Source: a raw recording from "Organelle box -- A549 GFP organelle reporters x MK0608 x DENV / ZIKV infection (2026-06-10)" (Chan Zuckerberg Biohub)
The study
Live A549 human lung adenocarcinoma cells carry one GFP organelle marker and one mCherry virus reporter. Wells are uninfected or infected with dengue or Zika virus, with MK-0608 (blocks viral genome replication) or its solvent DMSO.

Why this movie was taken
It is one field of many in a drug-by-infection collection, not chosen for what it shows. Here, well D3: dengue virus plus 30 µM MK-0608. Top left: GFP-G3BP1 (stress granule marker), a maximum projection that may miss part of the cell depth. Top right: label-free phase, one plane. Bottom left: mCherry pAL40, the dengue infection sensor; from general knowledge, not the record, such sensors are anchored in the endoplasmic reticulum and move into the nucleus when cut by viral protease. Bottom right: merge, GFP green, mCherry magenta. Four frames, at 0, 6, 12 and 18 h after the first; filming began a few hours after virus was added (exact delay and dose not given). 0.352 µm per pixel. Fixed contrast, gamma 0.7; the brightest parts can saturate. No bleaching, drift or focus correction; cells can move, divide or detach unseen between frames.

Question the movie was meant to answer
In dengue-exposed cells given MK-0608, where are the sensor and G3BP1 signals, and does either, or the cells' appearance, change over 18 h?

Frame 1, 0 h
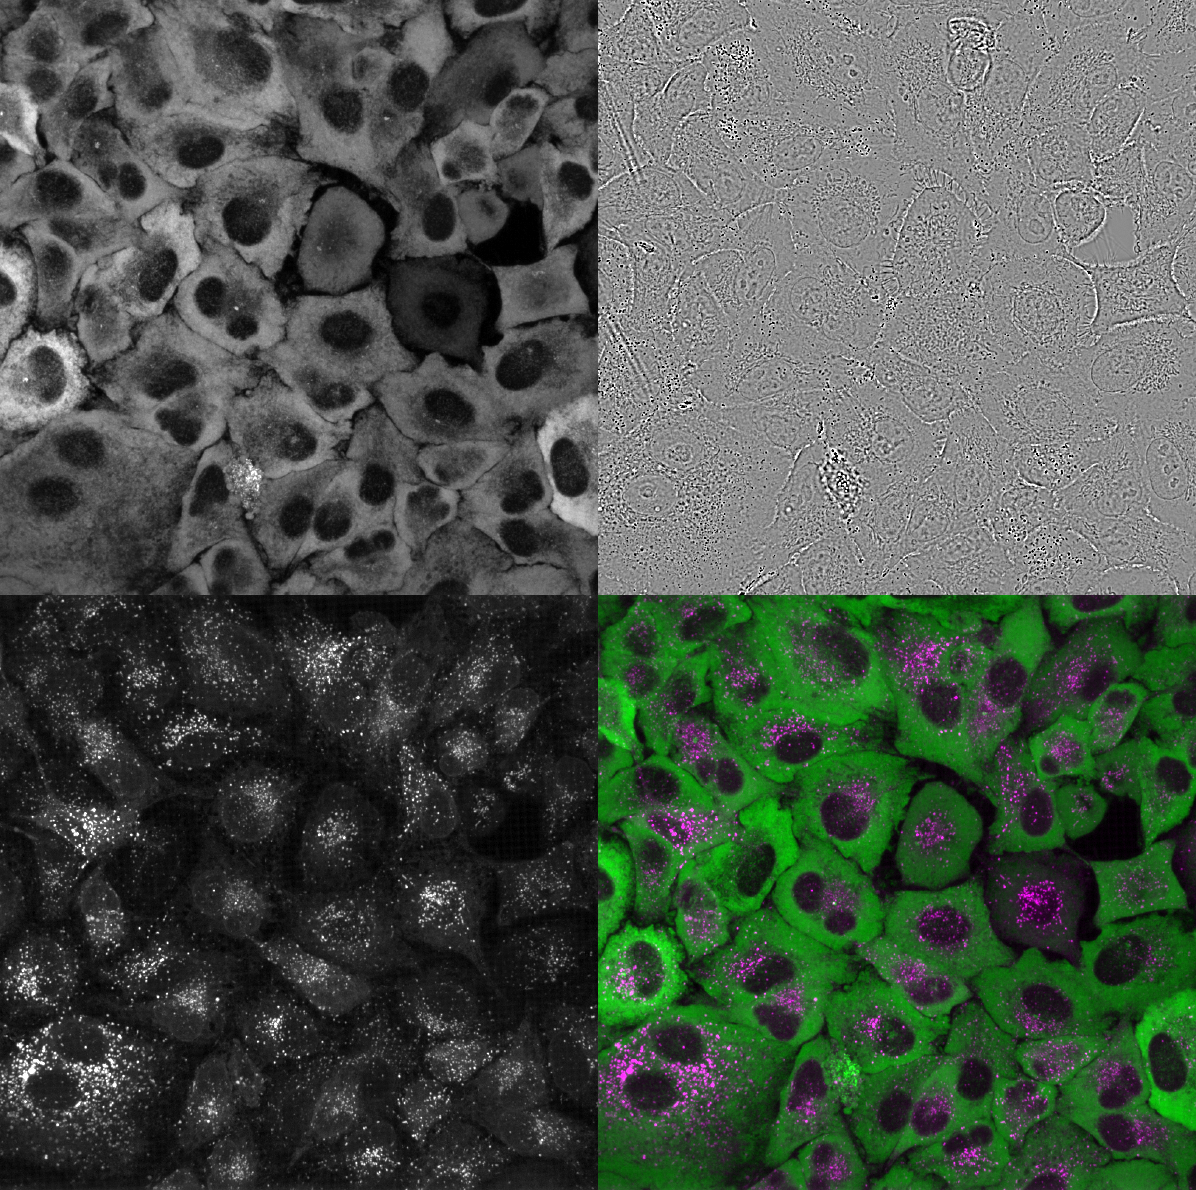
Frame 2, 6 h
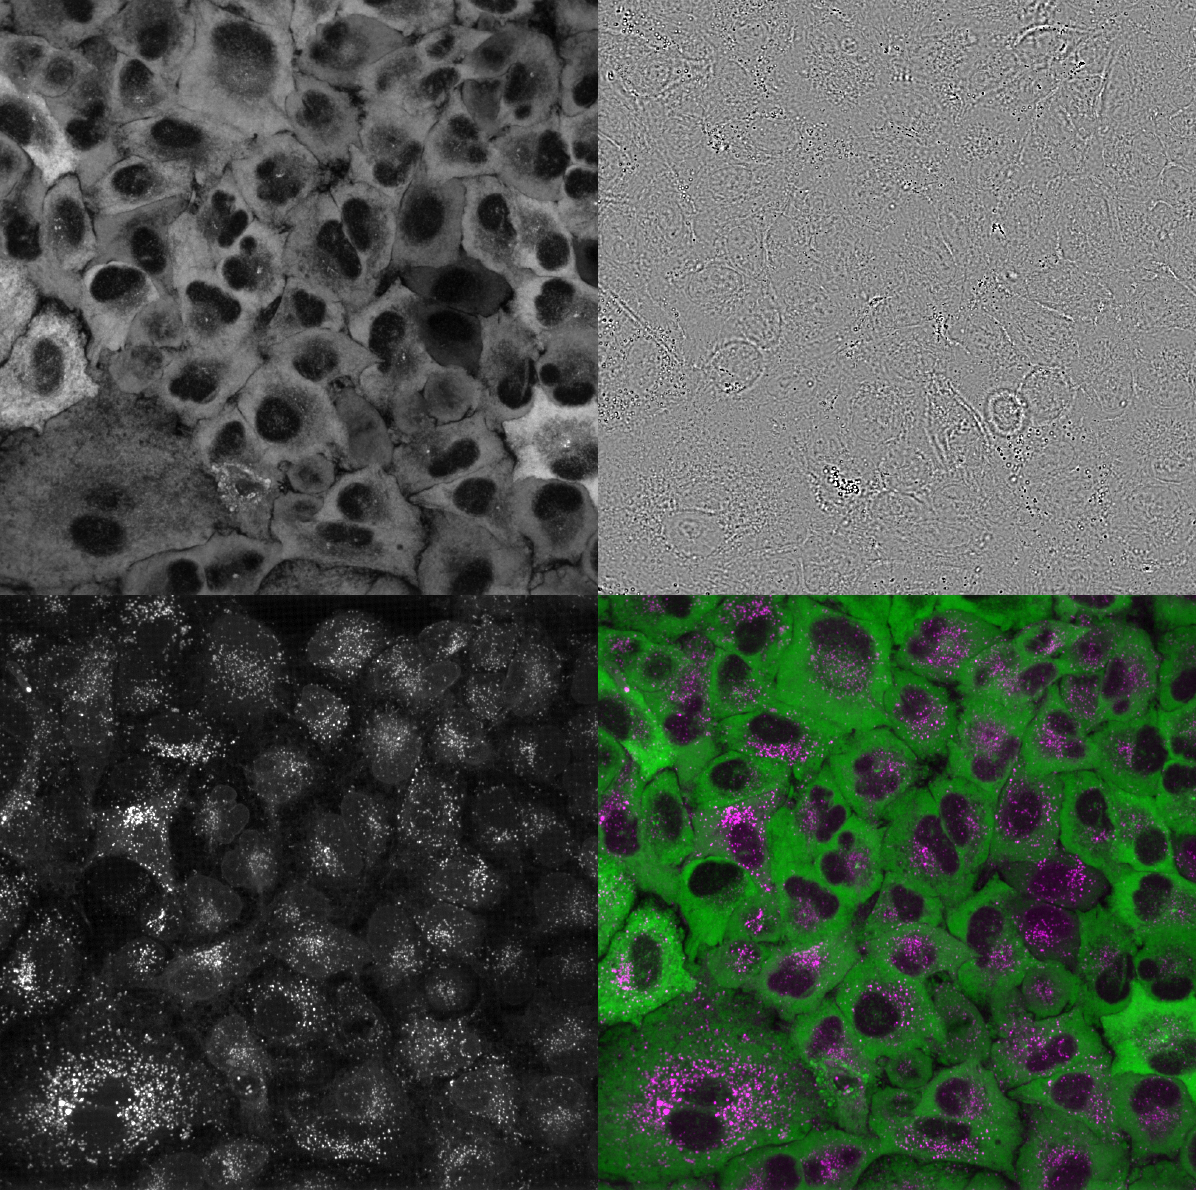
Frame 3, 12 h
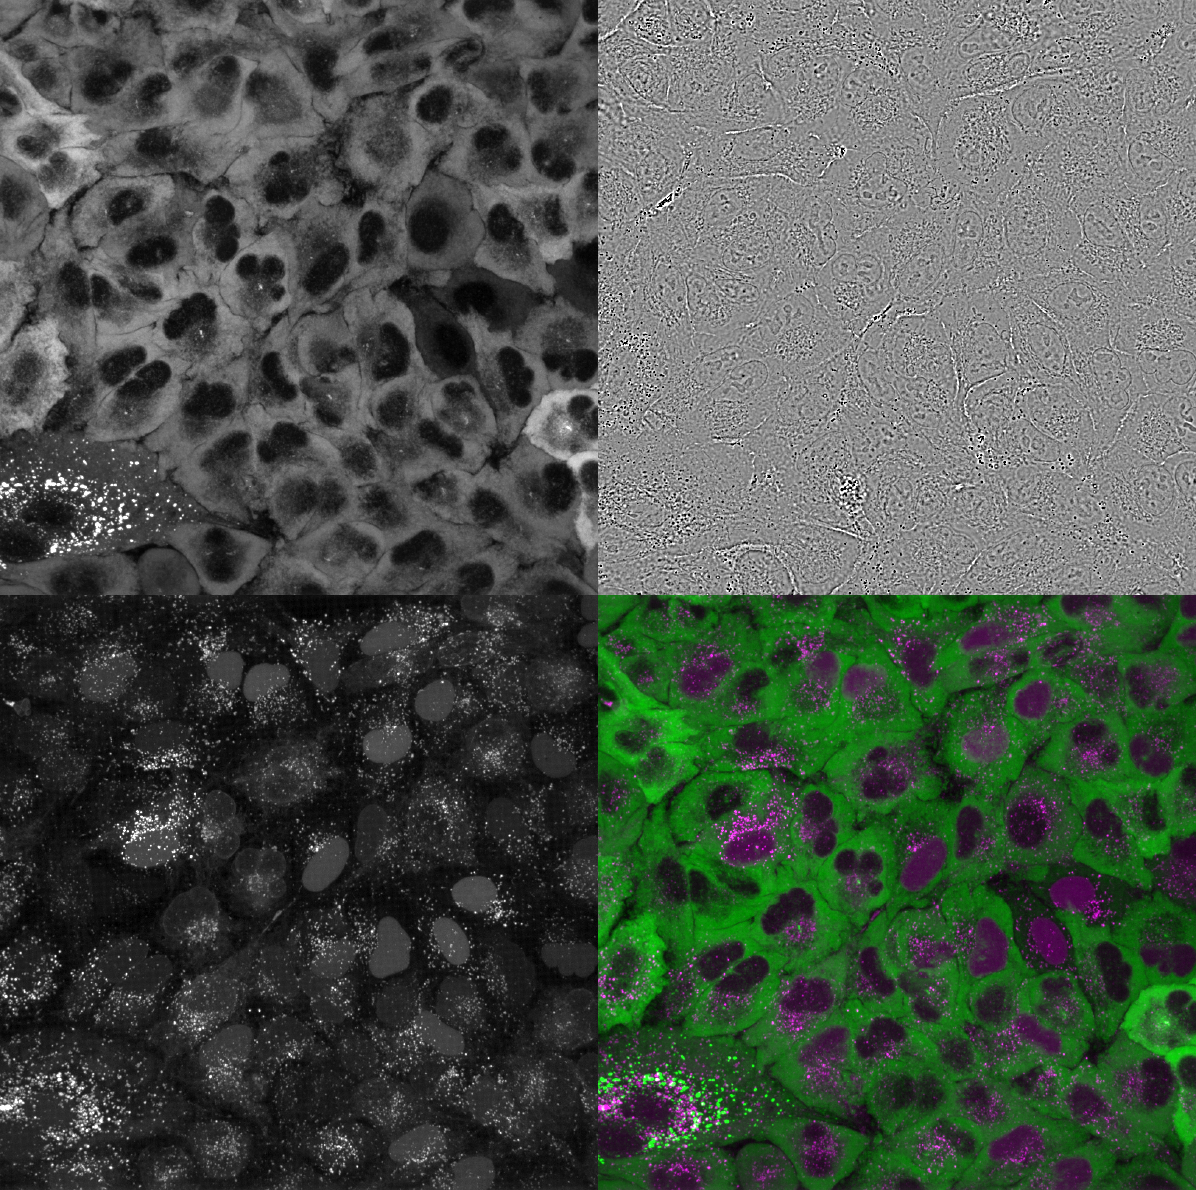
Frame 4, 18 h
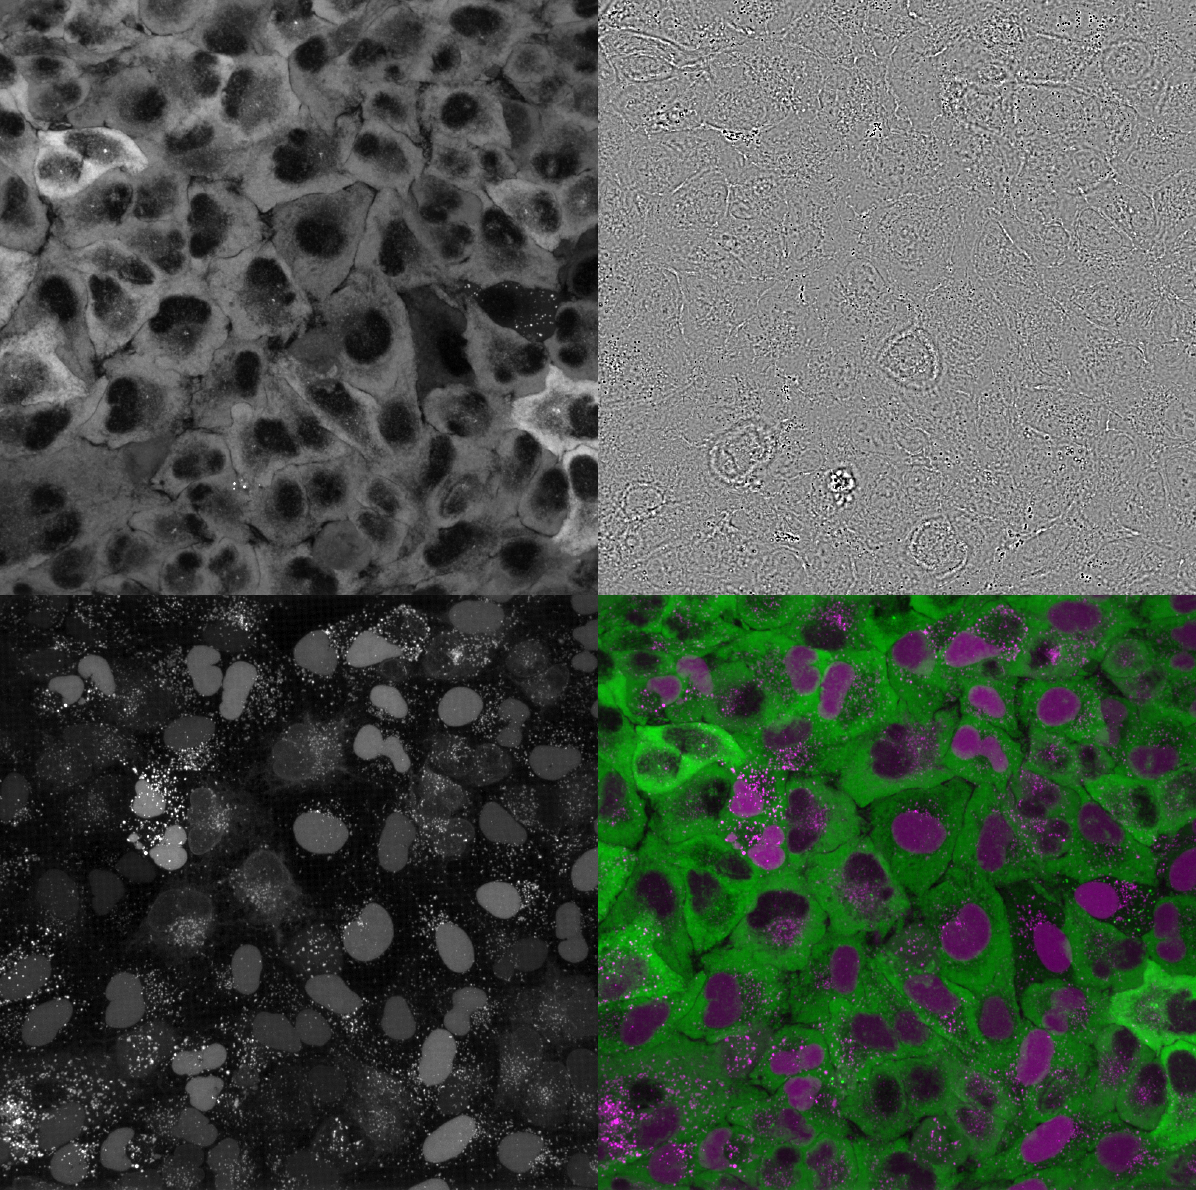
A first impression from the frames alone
Sensor release under MK-0608 is late but then spreads through much of the field. Frames: nuclei hold only haze at 6 h, about 20 are filled at 12 h and about 50 at 18 h, with early positives brightening. The earlier notes put vehicle fields roughly six hours ahead. Established: a nucleoside polymerase inhibitor should block genome copying but not translation of incoming RNA. Inference: either replication is slowed below the reporter threshold and then crosses it, or protease from unreplicated genomes slowly accumulates, or drug activity falls with time. Lower dose per cell in this denser layer could also delay release.

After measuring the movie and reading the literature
Dengue sensor reaches nuclei later in drug-treated well
In one well of dengue-infected lung cells given a drug that blocks copying of the viral genome, a sensor of viral protein-cutting still filled about two thirds of the nuclei counted after 18 hours of filming (about 156 of 235), but several hours later than in one untreated infected well; the drug is the likely but untested cause.

What cannot be tested here comes first. No viral RNA, protease level, virus dose or drug-addition time is recorded, and each condition is one well. The cause of the delay is therefore inferred.

What is seen: the red dengue sensor, thought from general knowledge to be ER-anchored until viral protease cuts it, lies in puncta and cytoplasmic haze at 0 and 6 h in the main field. Nuclei fill in part of the field at 12 h and in most of it at 18 h. Counting nuclei clearly brighter than their surroundings gives about 19 of 85 at 12 h and 48 of 88 at 18 h; two other counts give 21-24 and 43-53. A few cells may have begun by 6 h: 10 of 79 score positive, against 0 of 64 in uninfected cells, although none is clean by eye.

Three fields of the drug well together reach 77 of 230 nuclei at 12 h and 156 of 235 at 18 h. Two fields of the vehicle well reach 106 of 121 at 12 h and 107 of 114 at 18 h. An uninfected drug-treated field scores 2 of 65 at 18 h, and none is convincing by eye. The lag averages 7-8 h but ranges from 5 to 12 h between field pairs, with frames only 6 h apart.

Could processing create this? Haze above or below a nucleus can look nuclear when depth is collapsed, and fields differ in red background and starting level, which blurs the exact lag. It would not give sharp bright nuclei while surrounding haze falls. Saturation, repeated frames and bleaching do not explain it.

The likeliest reading, about 60%, is incomplete inhibition: genome copying is slowed and protease crosses the sensor's threshold late. The signal accelerates, its last step under drug resembling vehicle's first, and 30 uM is only about 2-6 times quoted flavivirus EC50s (PMC4862633). Against it, 11 uM nearly abolished Zika antigen in Vero cells in that paper, and a stable protease made from uncopied genomes would also accelerate; dengue replicons show an early peak that may be such translation (PMC4885077).

Crowding also goes with less filling at 18 h in two of three drug fields, though not the third. One similar-density pair still differs (33 of 74 against 62 of 71 at 12 h), so density alone is less likely; unequal virus dose remains open.

The nearest known work is FlavER (PMC9640912), a similar dengue reporter with onset at about 8 h, without a drug arm. What remains new is this readout under MK-0608 in one well: a predictable result, useful mainly as a caution that 18 h shows less difference between the wells (66% against 94%) than 12 h (33% against 88%).

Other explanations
1. Protease from unreplicated incoming genomes accumulates slowly: about 13%. For: input RNA is probably translated before replication in dengue replicons (PMC4885077). Against, weakly: the rise is steep and late and 156/235 nuclei are filled; but a stable protease on a stable substrate also accelerates. Not excluded.

2. Drug weakens with time, or was added late: about 10%, overlapping with partial inhibition. Nothing recorded.

3. Well difference in virus dose, density or start time with no drug effect: about 12%. Density alone is weakened, not excluded, by one similar-density pair: D3_11 (64-79 nuclei) v C3_1 (61-71) is 13/79 v 22/61 filled at 6 h and 33/74 v 62/71 at 12 h; its interpolated lag (5.3 h) is shorter than one frame interval. For density: local crowding goes with less filling at 18 h in D3_2 (Spearman -0.41) and D3_11 (-0.47), and at earlier frames in vehicle (C3_3 6 h -0.43; C3_1 12 h -0.31). Not in D3_8 (+0.11), nor significantly in D3_2 or D3_11 at 12 h. Uninfected cells also give -0.33 at 12 h, so part may be segmentation. The field with most nuclei is slowest. Dose cannot be checked.

4. Second-round spread: not tested well. Neighbour correlation 0.20-0.37 in drug fields at 12 h, and 0.40 in D3_11 at 18 h, but 0.38-0.51 in uninfected cells, so uninformative.

5. Imaging artefact or drug-induced sensor relocation: under 3%. Overlap of haze above or below the nucleus can mimic dim nuclear signal, but not sharp bright nuclei with falling surroundings; the uninfected drug field shows none.

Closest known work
Nearest: PMC9640912 (opened), FlavER, an ER-anchored NLS reporter in U2OS cells; dengue causes nuclear translocation from about 8 h and half-maximum at about 14 h after infection, none in mock. Same kind of readout; vehicle timing here is compatible but the start of filming is not exactly known. It has no antiviral arm. What is left as new: this readout under MK-0608 in A549 cells, late but in about two thirds of counted nuclei, in one well.

PMC12336820 (opened): same reporter family; onset 8 or 12 h, half-maximum 13 or 17 h depending on the cut sequence; passages read show no polymerase inhibitor.

PMC4862633 (opened): 7DMA = MK-0608 inhibits Zika RNA and antigen in Vero cells, works if added up to about 10 h, delays disease in mice; quotes flavivirus EC50 5-15 uM including dengue. No dengue live-sensor time course.

PMC4885077 (opened): dengue replicon, early luciferase peak that may be input-RNA translation, then a replication peak.

PMC4697809 (opened): live dengue kinetics in A549; no nucleoside drug in passages read.

PMC10039358 (opened): another dengue polymerase inhibitor, time of addition.

PMC5697845 (abstract only): NS3-dependent nuclear-translocation dengue sensor.

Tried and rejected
A check gave no output (rewritten as). Neighbour clustering as evidence of spread was dropped because uninfected cells show it too. The field-overlap test was uninformative: same-well pairs peak at 0.55 and 0.59, but a different-well pair also reaches 0.55, so overlap is neither shown nor excluded. The shape of the rise does not separate residual replication from a stable protease made by input genomes. An earlier idea that a 6 h read would look like near-complete protection was dropped: 26/224 v 51/115 filled is a partial difference. Not opened because of the five-movie limit: D3_3, one more uninfected + drug field and both uninfected + vehicle fields. The last search was refused, so the literature search was not exhaustive.

